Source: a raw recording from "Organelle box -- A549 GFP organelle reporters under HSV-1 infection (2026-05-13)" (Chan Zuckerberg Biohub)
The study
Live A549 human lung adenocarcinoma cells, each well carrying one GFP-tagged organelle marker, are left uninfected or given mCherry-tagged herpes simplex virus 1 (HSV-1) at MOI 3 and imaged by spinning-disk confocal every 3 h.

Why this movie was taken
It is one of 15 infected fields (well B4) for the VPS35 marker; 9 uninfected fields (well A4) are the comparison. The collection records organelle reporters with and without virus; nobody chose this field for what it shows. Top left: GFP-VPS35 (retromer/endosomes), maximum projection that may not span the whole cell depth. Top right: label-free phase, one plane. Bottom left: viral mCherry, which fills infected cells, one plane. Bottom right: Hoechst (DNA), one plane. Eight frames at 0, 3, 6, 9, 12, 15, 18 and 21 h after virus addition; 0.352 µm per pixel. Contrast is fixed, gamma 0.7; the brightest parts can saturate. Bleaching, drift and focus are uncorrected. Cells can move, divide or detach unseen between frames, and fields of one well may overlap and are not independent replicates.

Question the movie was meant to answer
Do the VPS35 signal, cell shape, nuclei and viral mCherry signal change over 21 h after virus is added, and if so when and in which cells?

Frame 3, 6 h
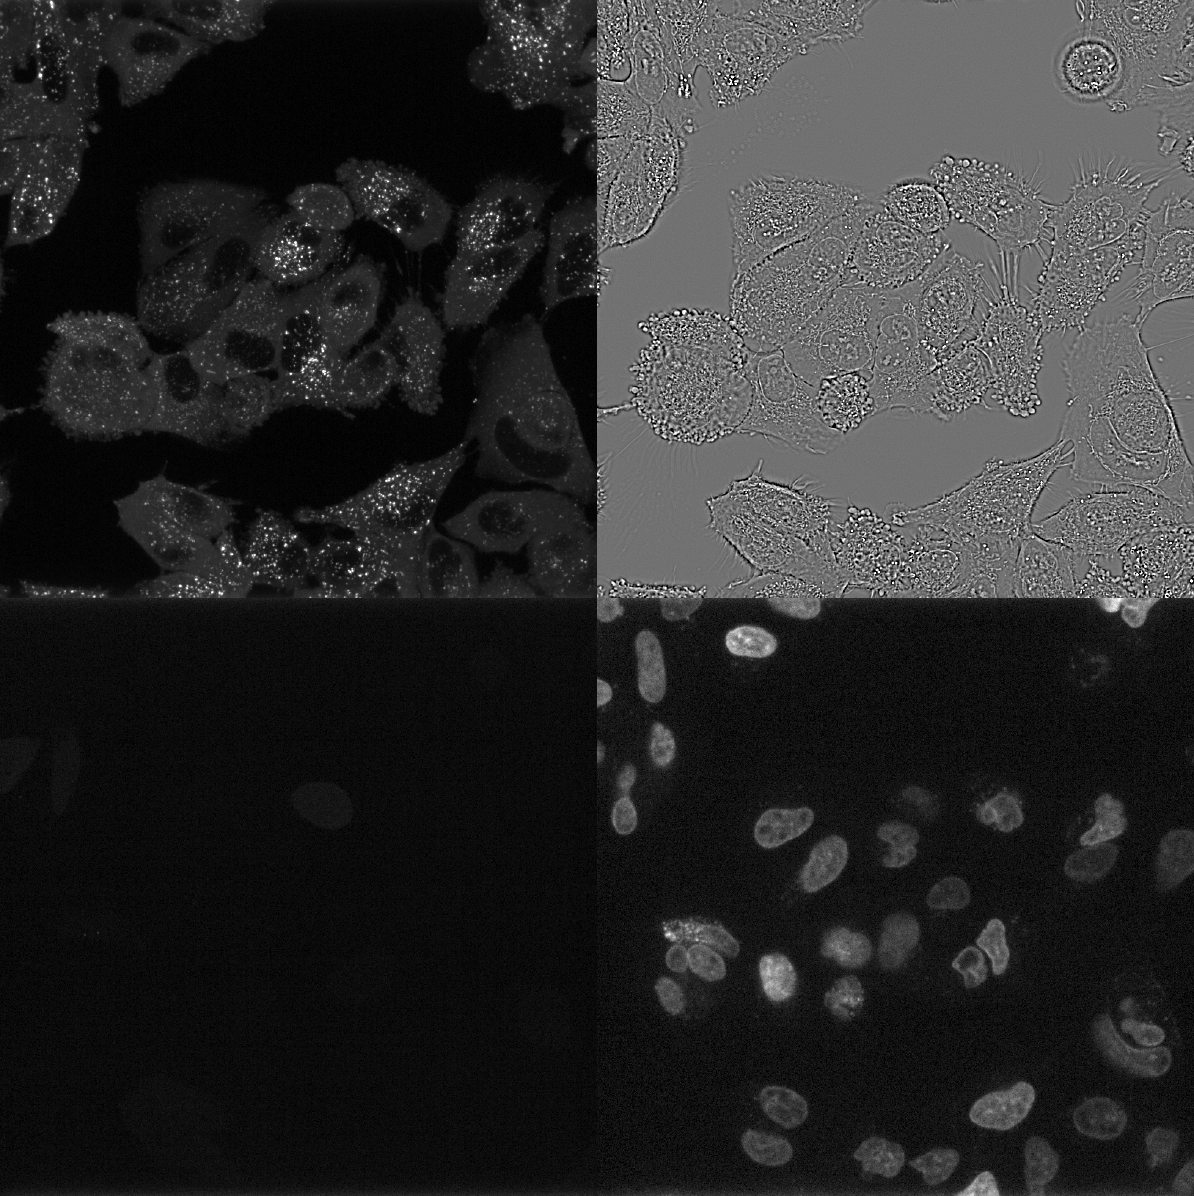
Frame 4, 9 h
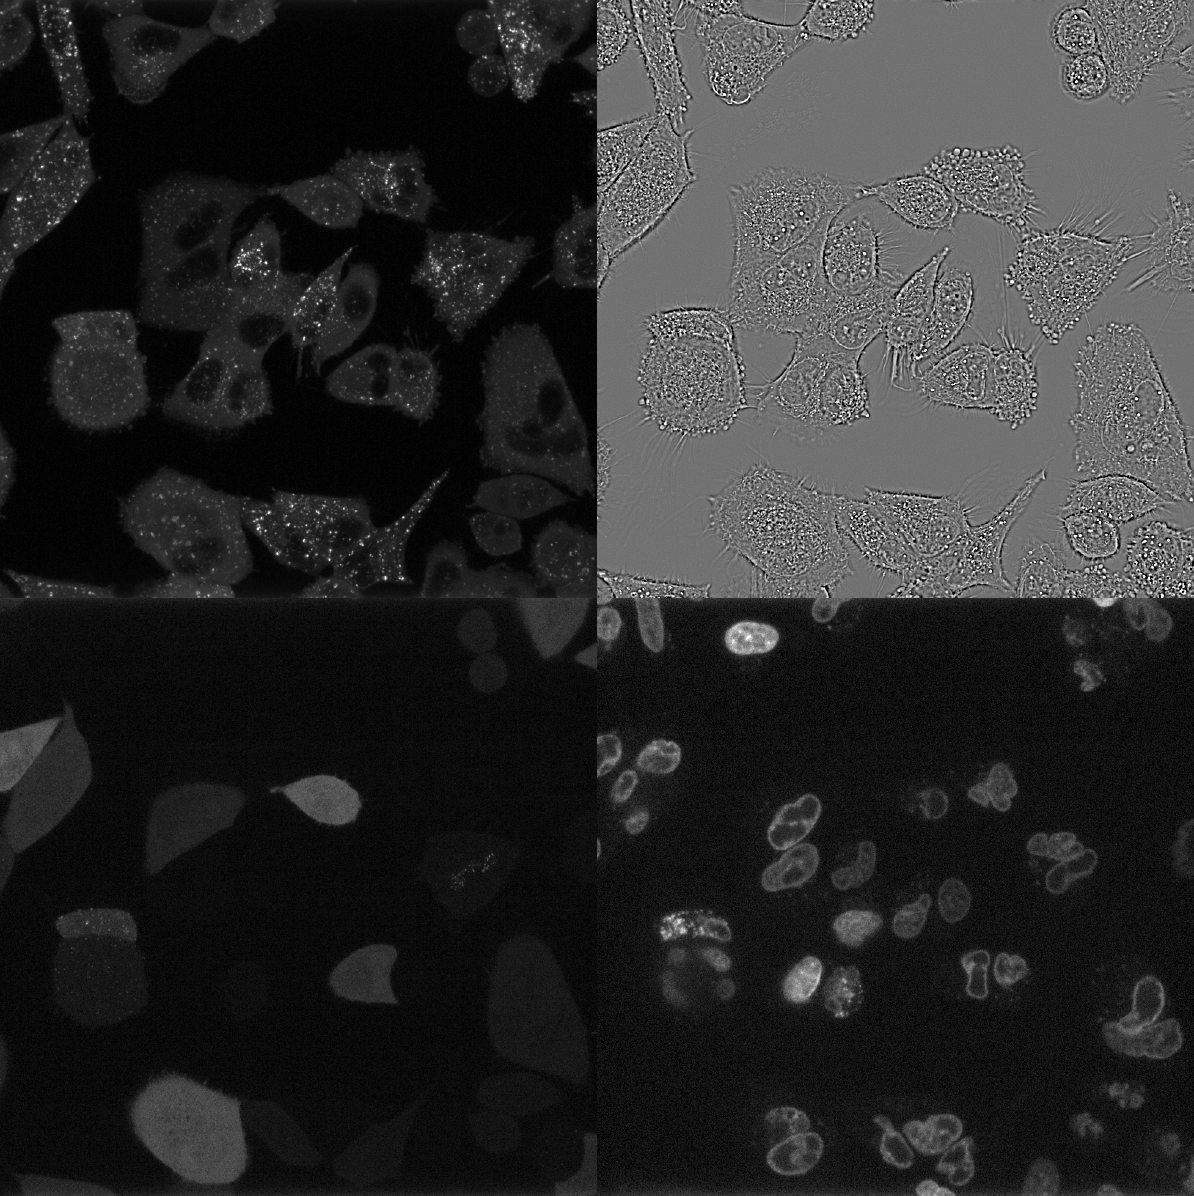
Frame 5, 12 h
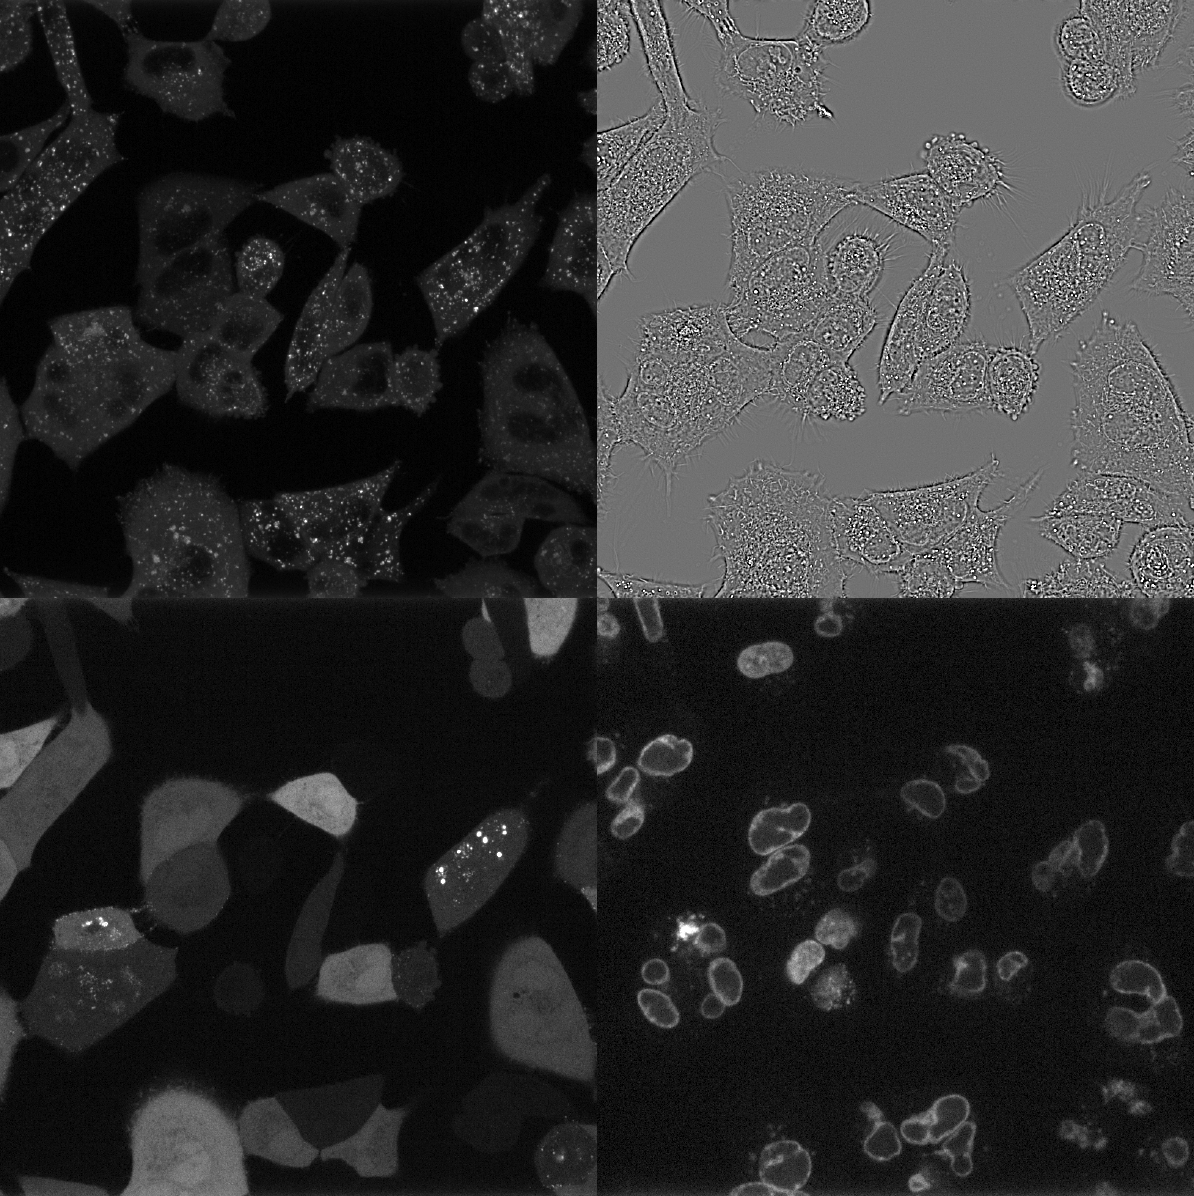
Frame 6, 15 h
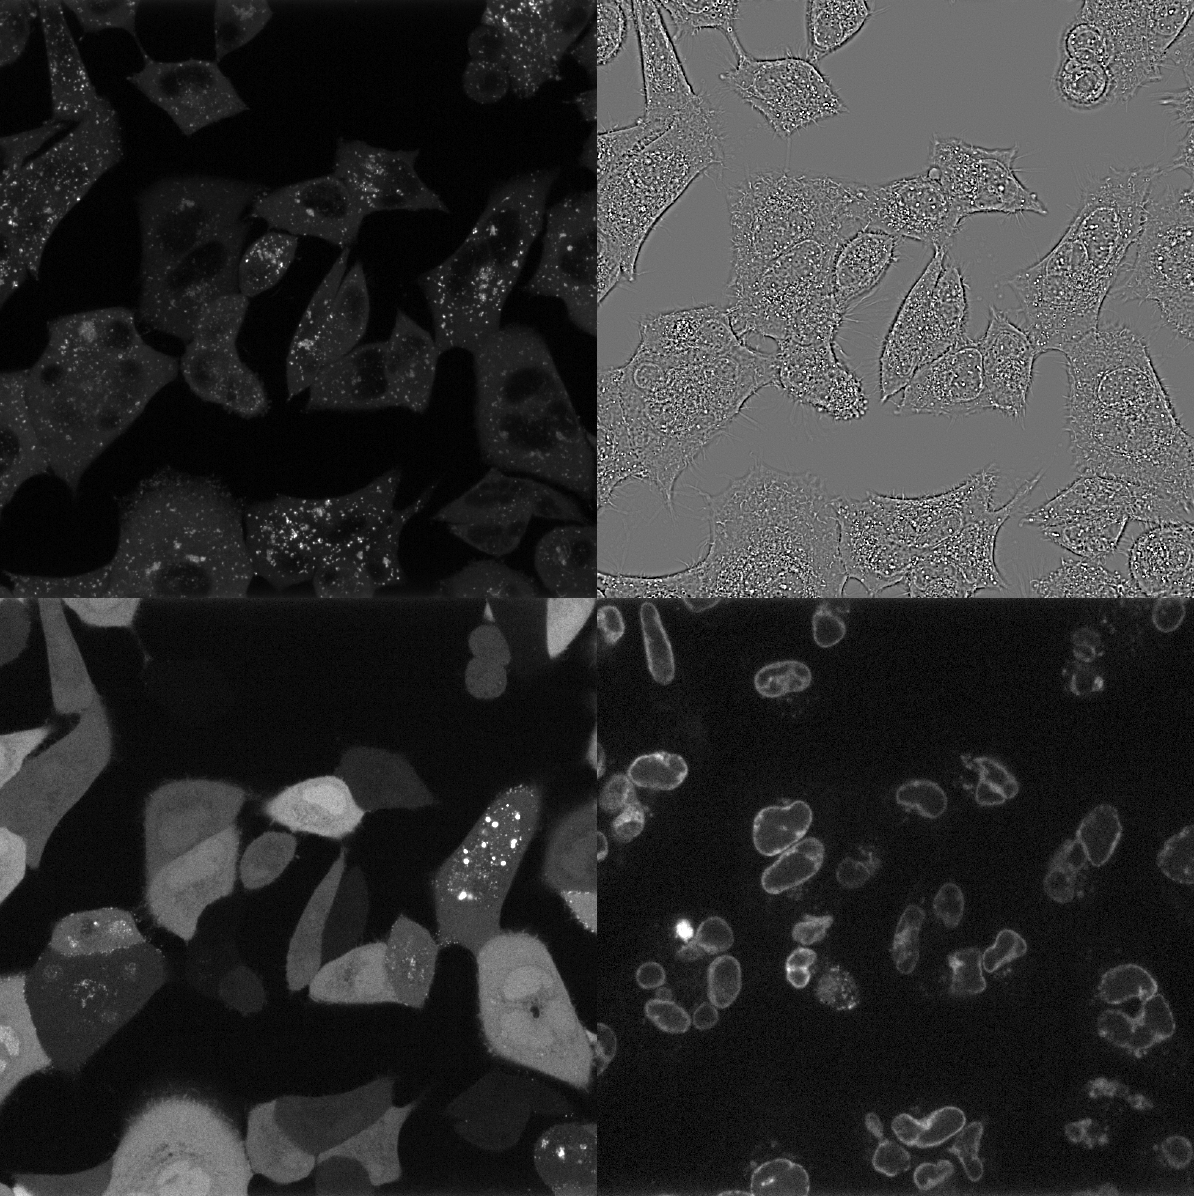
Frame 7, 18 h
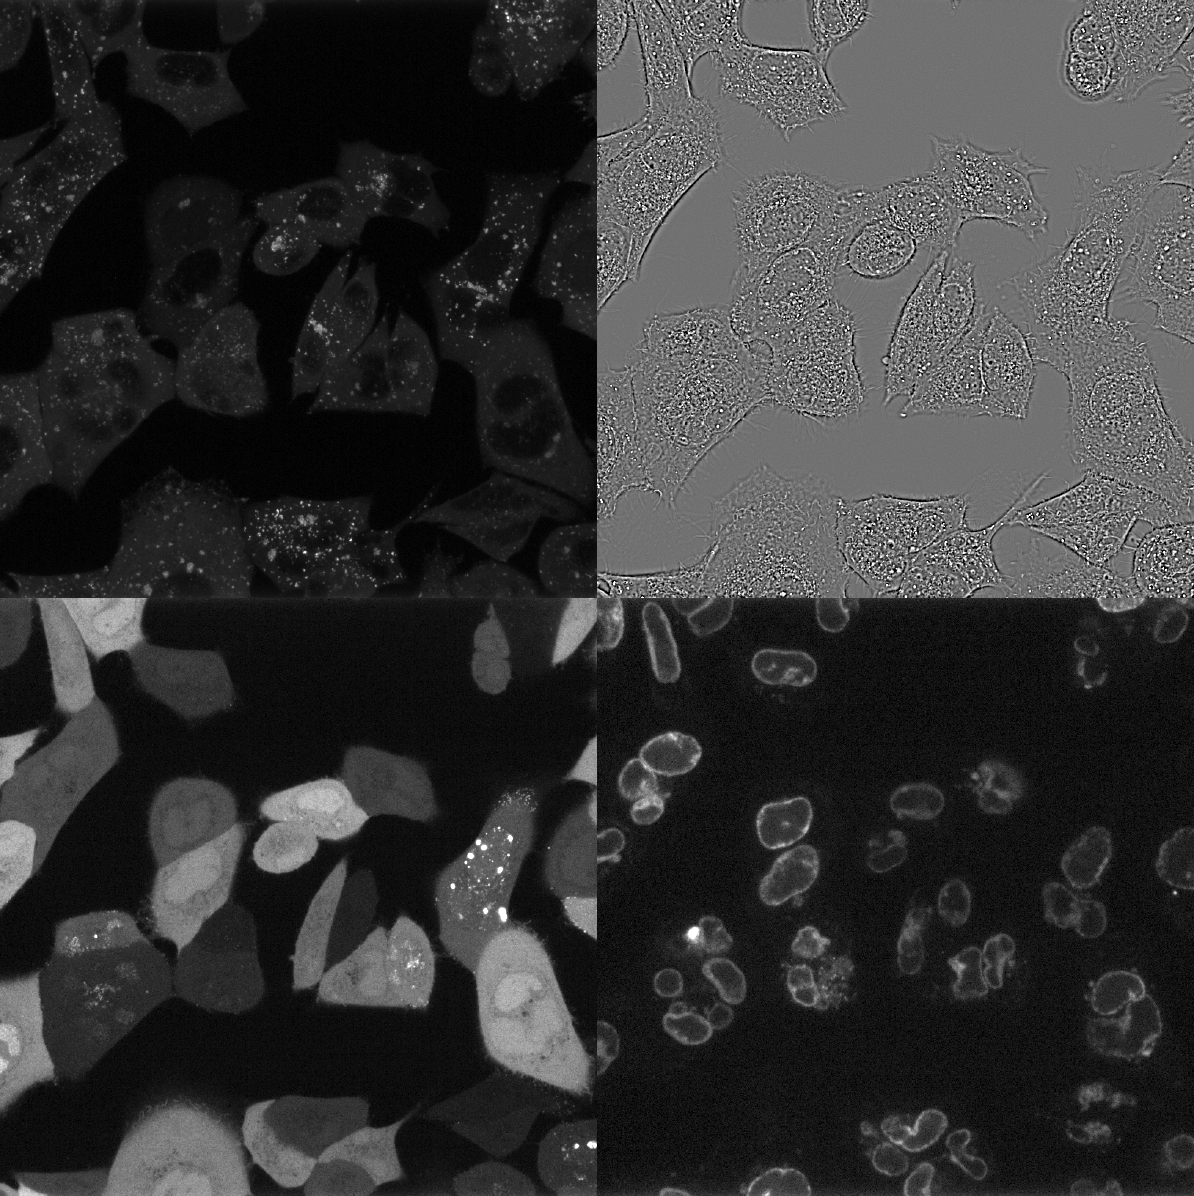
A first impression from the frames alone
Retromer puncta thin out early and across the sheet, uncoupled from how much viral mCherry a cell makes. Seen: VPS35 puncta are about a third sparser by 6 h, when few cells have detectable mCherry, about half at 9-12 h and about a third of the start at 21 h. mCherry-low cells share the loss, and one strong expresser kept bright puncta at 12 h. Earlier notes record that uninfected fields keep three quarters or more. Established: virion host shutoff protein arrives with the particle and can act before reporter expression; retromer cycles on and off endosomes. Inference: an incoming-particle effect, an early viral product or a secreted factor would each fit better than a late assembly effect. Because the diffuse pool also falls, loss of protein and release from membranes must be separated.

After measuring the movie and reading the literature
Retromer spots thin in herpes-infected cells
In three infected fields of one well, bright spots of an endosome-sorting protein became about 30% sparser in nine hours, beyond the dimming also seen in three uninfected fields, but whether this is independent of viral reporter level, and what causes it, is not shown.

The tests that would decide the cause could not be run: z-stacks, other organelle markers, endogenous VPS35 and altered virus. The test of dependence on viral mCherry came out borderline and mostly non-significant. What follows concerns three infected fields of one well and three uninfected fields of another.

Retromer coats small endosomes, so GFP-VPS35 appears as spots over a cytosolic haze. The reader's thinning is present: at fixed brightness the main field loses 31% of spot density at 6 h, 45% at 9 h and two thirds at 21 h. This exaggerates. Uninfected cells dim by 23-26%, and dimming the first frame in the computer removes 40% of countable spots. After scaling each frame to its own median, which the simulation shows is immune to dimming, density falls in 3 of 3 infected fields by 10-13% at 3 h and 29-33% at 9 h, then nearly levels off; 0 of 3 uninfected fields do this. The punctate share falls 23-28% by 9 h, mainly between 6 and 9 h, and was unchanged at 6 h in B4_2.

Could projection have produced it? Partly. Cells contract by 22-36% by 9 h, in step with the main loss, and a maximum projection of a thicker cell may hide spots. The 3 h loss came when area had hardly shrunk, so it is harder to explain that way. Protein loss is not excluded either: diffuse GFP is about 5 points below controls at 9 h and about 20 at 21 h.

Irregular blobs are seen from about 12 h, and large objects take a greater share of punctate area in 3 of 3 infected fields. Yet their density did not rise, so the share may grow because small spots disappear.

"Uncoupled from mCherry" is neither shown nor refuted. At 9 h positive tiles have lower punctate fraction in 3 of 3 fields, but p is 0.067, and only one of eight variants is below 0.05. At 12 h one field reverses; later correlations are mixed. mCherry-negative areas lose some spots by 6 h but little punctate fraction, and may be infected. An incoming-particle, early-product or secreted cause remains untested.

The record has no analysis. The nearest paper I opened, PMC7948757, shows staged Rab4a/EEA1 endosome relocation in HSV-1; PMC11445146 shows early Vps35 gathering in murine CMV. What is left as new is a measured VPS35 thinning in HSV-1, moderate in size and not yet separated from cell shape.

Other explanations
1. Bleaching or dimming with a fixed threshold. For: controls dim 23-26%, simulation removes 40% of spots. Against: normalised measures survive the simulation and stay flat in whole-field controls. Explains much of the apparent size; as sole cause about 5%.

2. Contraction, rounding and projection. For: area falls 22-36% by 9 h, timed with the main loss; a maximum projection that may not span a thicker cell can hide spots or raise haze. Against: the 3 h loss without contraction; conserved endosomes in less area should look denser (inference); tile area and eccentricity did not change the mCherry contrast (ratio 0.83 v 0.81), though these do not measure thickness. Main cause about 25%.

3. Lower VPS35 protein, for example by host shutoff. For: diffuse GFP slightly below controls at 9 h and clearly at 21 h. Against: punctate share falls more (23-28%) than the excess diffuse loss (about 5 points) at 9 h. Main cause about 10%.

Within a real infection effect, these causes are not separated: incoming particle, early viral product, secreted factor. mCherry-negative areas share some density loss at 6 h, which fits any of them, because mCherry-negative does not mean uninfected.

For the mCherry contrast: pre-existing low-puncta cells may simply express sooner; starting tile fractions are broad (10-90% 0.12-0.33). Not excluded. Some positive cells with many puncta and negative cells with few are visible at 9 h.

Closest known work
Nearest: PMC7948757 (opened, passages). In HSV-1-infected fibroblasts Rab4a and EEA1 early endosomes gather juxtanuclearly at the early-to-late transition, cluster at gC-rich membranes and respread. Same: early, staged endosome reorganisation in HSV-1. Left as new: VPS35, A549, and a measured thinning of small puncta over time.

PMC11445146 (opened, passages): murine CMV; Vps35 structures concentrate perinuclearly at 6 and 16 hpi with unchanged expression. Differs: other herpesvirus, mouse fibroblasts, fixed cells, accumulation rather than thinning.

PMC9262197 (opened, passages): HSV-1 soft X-ray tomography; more juxtanuclear vesicles of smaller mean width; no endosomal marker.

PMC8066283 (opened, passages): ectopic Vps35 lowers HSV-1 yield; passages read do not describe VPS35 distribution during infection.

PMC7539533 (opened, no match for VPS35/VPS26/retromer/SNX): HSV-1 time-course proteomics; data tables not available.

Not opened (abstracts): PMC7925104 (vhs shutoff), PMC8262985 (recycling membranes in HSV-1 envelopment).

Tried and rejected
Fixed-threshold counts as main measure: changed by simulated dimming.

Nuclear hollowing as a clock: controls had up to 52% of nuclei below the cut, so too unspecific in one plane.

First mCherry tile test, p 0.0066, included a bright band at the panel edge (visible); with edges removed p 0.067. I withdraw any claim of demonstrated coupling.

My first draft said VPS35 gathers into fewer, larger clumps and that the small-spot loss comes before any excess diffuse loss; object density and the 9 h diffuse values do not support either as stated.

First per-cell segmentation returned nothing; its replacement over-split some cells. Cells move too far in 3 h for systematic tracking. The two B4_14 cells that look depleted at 3 h and turn mCherry-positive by 6 h were judged by eye only. Two decoded folders I had not opened were left unused because of the five-movie limit.

